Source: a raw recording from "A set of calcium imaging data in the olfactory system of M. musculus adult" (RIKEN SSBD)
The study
In vivo two-photon GCaMP imaging of sensory neurons, their axon terminals in olfactory bulb glomeruli, and mitral/tufted cells, comparing nasal airflow (natural breathing, artificial sniffing or continuous flow) and odors at several dilutions.

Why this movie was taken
One recording of a series comparing periodic with continuous airflow; it was not chosen for what it shows. It films mitral/tufted cells (inferred to be dendrites in glomeruli) in a living mouse; GCaMP variant not recorded. Airflow is periodic, inferred as one artificial sniff per 0.6 s. The odor is 'Hex' (hexanoic acid or hexanal) 1:100, read from the file label; onset is inferred at about 54 s, not recorded, and odor end is unknown. Both panels show the same 509 x 24 µm strip, 0.66 µm per pixel. Top: GCaMP fluorescence (gray), lightly smoothed. Bottom: dF/F against the 47-52 s mean, 4 µm blur: black no change, red +30%, yellow +80%, white +150% or more, blue -25%, cyan -50%. 207 frames, 0.106 s apart, each the mean of 3 scans, cover 47.0-68.8 s of a 76 s recording. Detector offset is not subtracted; motion and bleaching are uncorrected.

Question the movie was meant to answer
Does mitral/tufted calcium signal change with periodic airflow and with odor, and if so where along the strip and with what timing?

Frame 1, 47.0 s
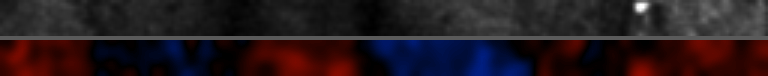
Mitral and tufted cells, the output neurons of the olfactory bulb, are being filmed through GCaMP, which brightens as calcium rises with synaptic input and spiking. Each cell typically sends its main dendrite into one glomerulus, where axons of sensory neurons sharing one odorant receptor release glutamate onto the tuft, while periglomerular and short-axon cells shape the response through inhibition. Other work shows that many sensory neurons also respond to airflow pressure, so odorless sniffs can drive this circuit rhythmically. The experiment asks how the odor at about 54 s alters activity already paced by airflow, probably one sniff per 0.6 s.

Before odor, the strip is already uneven. Calcium stands modestly above its own 47-52 s mean in several patches, including both ends of the strip, and below it in a broad stretch between them. These domains, roughly 60-100 µm across, are glomerulus-sized, so neighboring glomeruli are probably at different phases of the sniff cycle, or some are excited while others are suppressed. Because the reference averages several sniffs, below-mean calcium need not mean inhibition, and one frame cannot exclude noise or tissue motion. The compact, very bright spot is perhaps a cell body or strongly labeled process; its resting brightness alone does not show that it is active.

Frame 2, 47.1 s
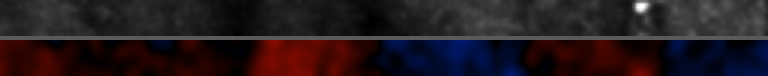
Neighboring groups of mitral and tufted dendrites are not moving together, but a single 0.1 s step, about a sixth of the presumed sniff cycle, cannot establish a rhythm. Dendrites in the domain left of the strip's middle hold calcium above their mean, slightly higher than before, while the broad stretch beside them stays below. That persistence across two frames makes frame-by-frame noise a less likely cause of those two domains.

The tissue beyond the bright spot, at the right end, instead goes from modestly above its mean to slightly below. GCaMP usually takes a hundred milliseconds or more to lose half its signal after calcium falls, so so quick a reversal could be the falling phase of a sniff-locked transient, but a small shift in tissue position or noise would look similar. If airflow drives it, the same domain should rise again about 0.6 s later.

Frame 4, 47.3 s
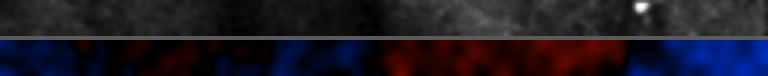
Neighboring groups of mitral and tufted dendrites now trade places, as expected if each glomerulus follows the sniff with its own delay. In the domain left of the middle, calcium drains stepwise over about 0.2 s, from clearly above its mean to below it; the left end falls alongside. The broad stretch next door stays low at first, then climbs above its mean within the last 0.1 s or so, and its raw fluorescence brightens too. Its dendrites are probably receiving a fresh burst of glutamate while their neighbors' calcium is being cleared.

The right end keeps falling, which weakens the noise explanation for its earlier drop; its decline began before that of the left-of-middle domain, so it probably leads in phase. Opposite changes in adjacent domains, with the bright spot staying put, argue against a sideways tissue shift, though not against movement in depth. Differences in receptor input or local inhibition could set these delays, but less than one cycle has been seen.

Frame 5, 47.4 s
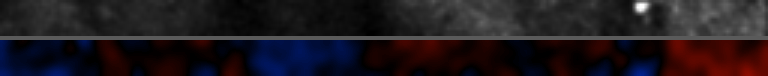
Mitral and tufted dendrites at the right end have probably received the next sniff's burst of excitation. Their calcium signal swings from well below its mean to clearly above it in a single 0.1 s step, after falling over the previous 0.2-0.3 s. A fast rise after a slower fall is what synchronous glutamate release and spiking, followed by calcium clearance, would produce. The rebound comes about 0.4 s after the first frame, when this domain was perhaps already past its peak, so a 0.6 s cycle remains plausible but unproven.

The rise fills the domain and stops sharply just beyond the bright spot, which stays in place. This suggests a glomerular boundary rather than sideways motion, though movement in depth could still contribute. The broad stretch, which rose one frame earlier, is already weakening, while the left-of-middle domain remains low. Excitation therefore seems to reach these glomeruli at staggered times, before any odor.

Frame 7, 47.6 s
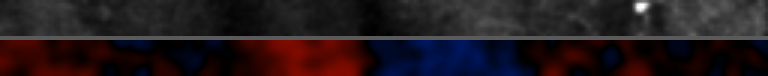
Mitral and tufted dendrites in the left-of-middle domain are excited again about 0.6 s after they were last high. Their calcium climbs from below its mean at 47.4 s to clearly above it at 47.6 s, and the left end rises with it. The broad stretch drains below its mean, so the pattern now resembles the first frame, the first direct support for a cycle near the presumed sniff interval, though only one return has been seen.

The right end peaks at 47.5 s, then falls to near its mean as the left-of-middle domain is still rising, so it leads by roughly 0.1 s. The sharp edge between the rising domain and the falling stretch follows a dim gap that stays put, probably a border between glomeruli with different sniff delays.

The right end falls less steeply than it rose: about 13% of its mean in one 0.1 s step, against about 21% in the first step of the rise. A steep rise and slower fall fit synchronous glutamate release followed by calcium clearance, although movement in depth is not excluded from one cycle.

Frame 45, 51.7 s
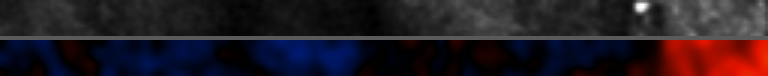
Mitral and tufted dendrites still follow the sniff cycle after several seconds, with little lasting change in the balance between glomeruli. At the right end calcium now goes from roughly 14% below its mean to about 22% above within 0.2 s. That is the largest of its peaks so far, the others lying between about 12 and 17%, and peaks recur every 0.6 s, supporting the presumed sniff interval. The left-of-middle domain rises only slightly above its mean on its last full cycle, well short of its level at 47.6 s, but its peaks have varied between about 4 and 12% and its average swing is unchanged.

The order survives: right end, then left-of-middle domain with the left end about 0.15 s later, then the broad stretch near 0.4 s, then the right end again. Such stable delays suggest fixed differences in receptor input or local inhibition. The unequal peaks are probably cycle-to-cycle variation in drive or excitability, helped by sampling a 0.6 s cycle only every 0.1 s. The right end's fall takes about 0.3 s, longer than its rise and plausible for calcium clearance, though movement in depth remains possible.

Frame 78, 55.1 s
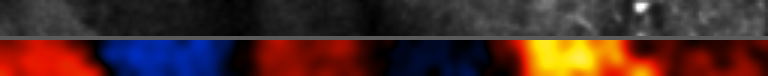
Mitral and tufted cells of three glomeruli are now strongly excited, almost certainly by the odor reaching the nose on an inhalation. Within one sniff, starting near 54.6 s, calcium climbs at the left end first of the three, to about double its mean. The left-of-middle domain and the one just before the bright spot follow, peaking 0.1-0.2 s later at about +70% and +140%; patches of the latter exceed +150%, and its branching dendrites become visible. These delays probably reflect receptor affinity and local circuitry. All three decline by 55.1 s but remain elevated, so the odor response partly spans the sniff.

The neighborhood is selective. The domain beside the left end sinks to about 15% below its mean, perhaps through inhibition from periglomerular or short-axon cells, though lost airflow drive would look alike. The right end rises together with the left end and is already falling when the left end peaks. It reaches about +33%, above every pre-odor peak (at most +22%), so odor probably adds to its airflow drive. Fixed edges and unequal changes make movement an unlikely cause. The "broad stretch" itself stays near its mean during this first odor sniff; the glomerulus that responds is its neighbor toward the bright spot.

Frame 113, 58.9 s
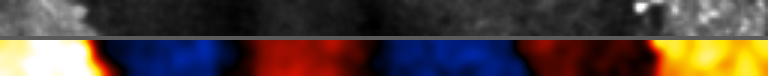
Mitral and tufted cells have redistributed their odor response: two glomeruli have strengthened while two have weakened. The glomerulus just before the bright spot peaks near +40% instead of about +140%, and the left-of-middle one near +45% instead of about +70%, probably through receptor adaptation, reduced glutamate release or growing inhibition. In other work, repeated odor inhalations make glutamate input grow in some glomeruli and adapt in others [PMC8059884], so part of this divergence may arise at the sensory synapse.

The left end peaks around +150% or more and stays above its mean between sniffs. At its edge, a round, roughly 10 µm structure, probably a tufted cell body, has become visible and stays bright while the surrounding dendrites dim, suggesting slower somatic calcium clearance or sustained firing.

The right end now swings from about -10% to +70-80%, having grown over the first several odor sniffs. It still leads, followed by the left end within about 0.06 s, then the left-of-middle domain and the one before the bright spot.

The two intervening domains stay below their means throughout the sniff, as inhibition or loss of airflow drive would produce; bleaching may contribute.

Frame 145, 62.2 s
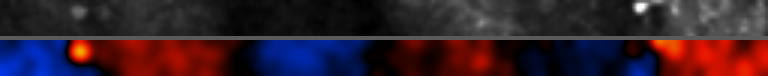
Mitral and tufted cells have left the strong odor state. The left end's last burst, near 60.1 s, is still full-sized and the next sniff brings none, so the odor probably ended rather than the receptors adapting. The left end and left-of-middle glomeruli now lie about 10-15% below their means with little rhythm, suggesting post-odor inhibition, hyperpolarization or fatigued sensory input; bleaching may add to it.

The right end responds to odor offset in two phases. From about 60.6 to 61.1 s it sits some 20% below its mean, deeper than its usual pre-odor trough, and misses one airflow peak. It then climbs, and by 61.8-62.2 s swings between about +20 and +40%. The domain beside the left end peaks on schedule at 61.0 s, so a sniff probably did occur; transient suppression followed by rebound or lingering excitation would fit.

That domain and the one beyond left-of-middle again rise late in each sniff, after the right end, to about +15% and +10%, the first well above its pre-odor peaks. Bleaching therefore cannot have caused their suppression during odor; release from inhibition or returning airflow drive could explain the rise. The probable tufted cell body remains near +55% after the left-end dendrites have dimmed, favoring prolonged firing or very slow clearance, or input from another glomerulus.

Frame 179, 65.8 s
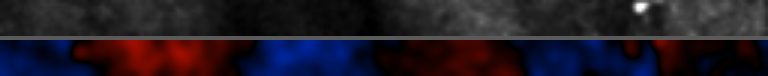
Mitral and tufted cells are returning to the airflow-paced pattern seen before the odor. At the right end, the calcium plateau of 62.2 s has drained over several sniffs, and the signal again swings each sniff, from near its mean to about +27% and back within roughly 0.6 s. Its troughs remain shallower than the roughly -13% typical before odor, so some residual excitation probably persists.

The left end and left-of-middle glomeruli have regained a weak rhythm. They climb from below their means to about their means some 0.2 s after the right end peaks, then fall again; their two recovered neighbors follow, the one beside the left end to about +14%, still more than before odor. This restored order supports delays set by stable receptor input or circuitry. The low ceiling probably reflects lingering inhibition or fatigued sensory input, though bleaching could contribute.

The probable tufted cell body has faded from about +55% to roughly +10-15%, with little sniff modulation. A decline lasting seconds fits waning firing or unusually slow somatic calcium clearance.

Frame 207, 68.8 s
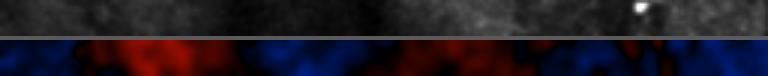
Mitral and tufted cells have nearly regained their pre-odor, airflow-paced activity, but recovery differs between glomeruli. At the right end, calcium climbs from near its mean to about +20% within 0.2 s, then drains to about 6% below it 0.3 s later. The residual excitation inferred at 65.8 s has therefore largely gone, and the whole cycle again takes about 0.6 s.

The left-of-middle glomerulus follows by roughly 0.1 s and now just exceeds its mean. The two recovered neighbors are highest last, about 0.3 s after the right end, the one beside the left end near +13%, still above its pre-odor peaks. The same order before and after odor favors stable delays in receptor input or local circuitry.

The left end and the domain before the bright spot, both strongly driven by odor, stay at or just below their means. Lingering inhibition or fatigued sensory input could explain this; the right end's near-normal peaks argue against uniform bleaching, though local bleaching remains possible. The probable tufted cell body has faded to within about 5% of its mean, so its prolonged calcium elevation has essentially ended.

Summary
Sensory axons excite mitral and tufted dendrites inside glomeruli, and local interneurons shape each glomerulus's response. Before odor (47.0-54.5 s), calcium in several glomerulus-sized domains rises and falls about every 0.6 s. The right end swings most (about 15% either side of its mean) and leads, followed by the left-of-middle domain with the left end, then the intervening domains.

At about 54.6 s, odor probably reaches the nose on an inhalation. Three glomeruli respond strongly, and the right end more weakly at first. Left-end calcium then pulses on ten successive sniffs. By 58.9 s the glomerulus before the bright spot has weakened from about +140% to +40% and the left-of-middle one from about +70% to +45%, the left and right ends have strengthened, and two intervening domains stay below their means.

The pulses stop after the one at 60.1 s without fading first, so odor offset is likelier than adaptation. The right end then drops about 20% below its mean for roughly 0.5 s, missing one airflow peak, before rebounding to +20-40%. By 62.2 s the left-end dendrites lie below their mean, while the right end and a probable tufted cell body stay elevated. By 68.8 s the airflow-paced order has largely returned, with lower peaks where odor drive was strongest.

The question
Odor clearly changes mitral/tufted calcium, from about 54.6 to 60.5 s, and does so selectively: the left end, left-of-middle, pre-bright-spot and right-end domains are excited, while two intervening domains are lowered. The second periodic trial repeats this pattern.

A 0.60 s rhythm appears before odor, with glomerulus-specific delays of about 0.15-0.4 s behind the right end, and returns afterward. In the companion recording with continuous airflow, oscillation at this period before odor is at most about 1.5% in every domain, against about 4-15% here, so periodic airflow is the likely cause. Odor-evoked pulses persist there, as expected if the odor itself is pulsed. Lateral tissue movement at the sniff period is under 0.1 µm. Staggered timing and a steeper rise than fall favor neural activity; movement in depth driven by the airflow is unlikely but not excluded. This rests on one continuous and two periodic trials, without an airflow trace.

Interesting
1. The probable tufted cell body accumulates calcium across sniffs: its troughs fill in during odor. It then fades with a time constant of about 2.3 s, whereas nearby dendrites drop below their mean within about 0.7 s of their last peak. Slow somatic clearance or prolonged firing could explain this. The difference is clear and recurs in the second trial; the cell's identity and the mechanism are not known. Patch recording with simultaneous imaging would test them.

2. Glomeruli leave the odor state differently. The left end and left-of-middle undershoot and lose much of their rhythm, the right end dips and rebounds, and the domain beside the left end, low during odor, afterward peaks at about twice its pre-odor level. Lateral inhibition and its release, or changes in sensory input, could explain this. Elsewhere, suppressed mitral/tufted calcium nearly always came with reduced glutamate input [PMC8059884], so the input explanation deserves weight. I am fairly sure of the pattern, less of its cause. Glutamate or sensory-axon imaging and local GABA-receptor block would separate these.

3. Odor brings the left end forward in the sniff. It lags the right end by about 0.14 s during airflow alone but only about 0.06 s throughout odor, in both periodic trials, and lags again afterward. At onset the two rise together and the right end still peaks first. Strong receptor drive may advance firing, though a larger response also shifts the apparent peak. Confidence is moderate. Repeated trials at several dilutions, with recorded airflow, would test it.

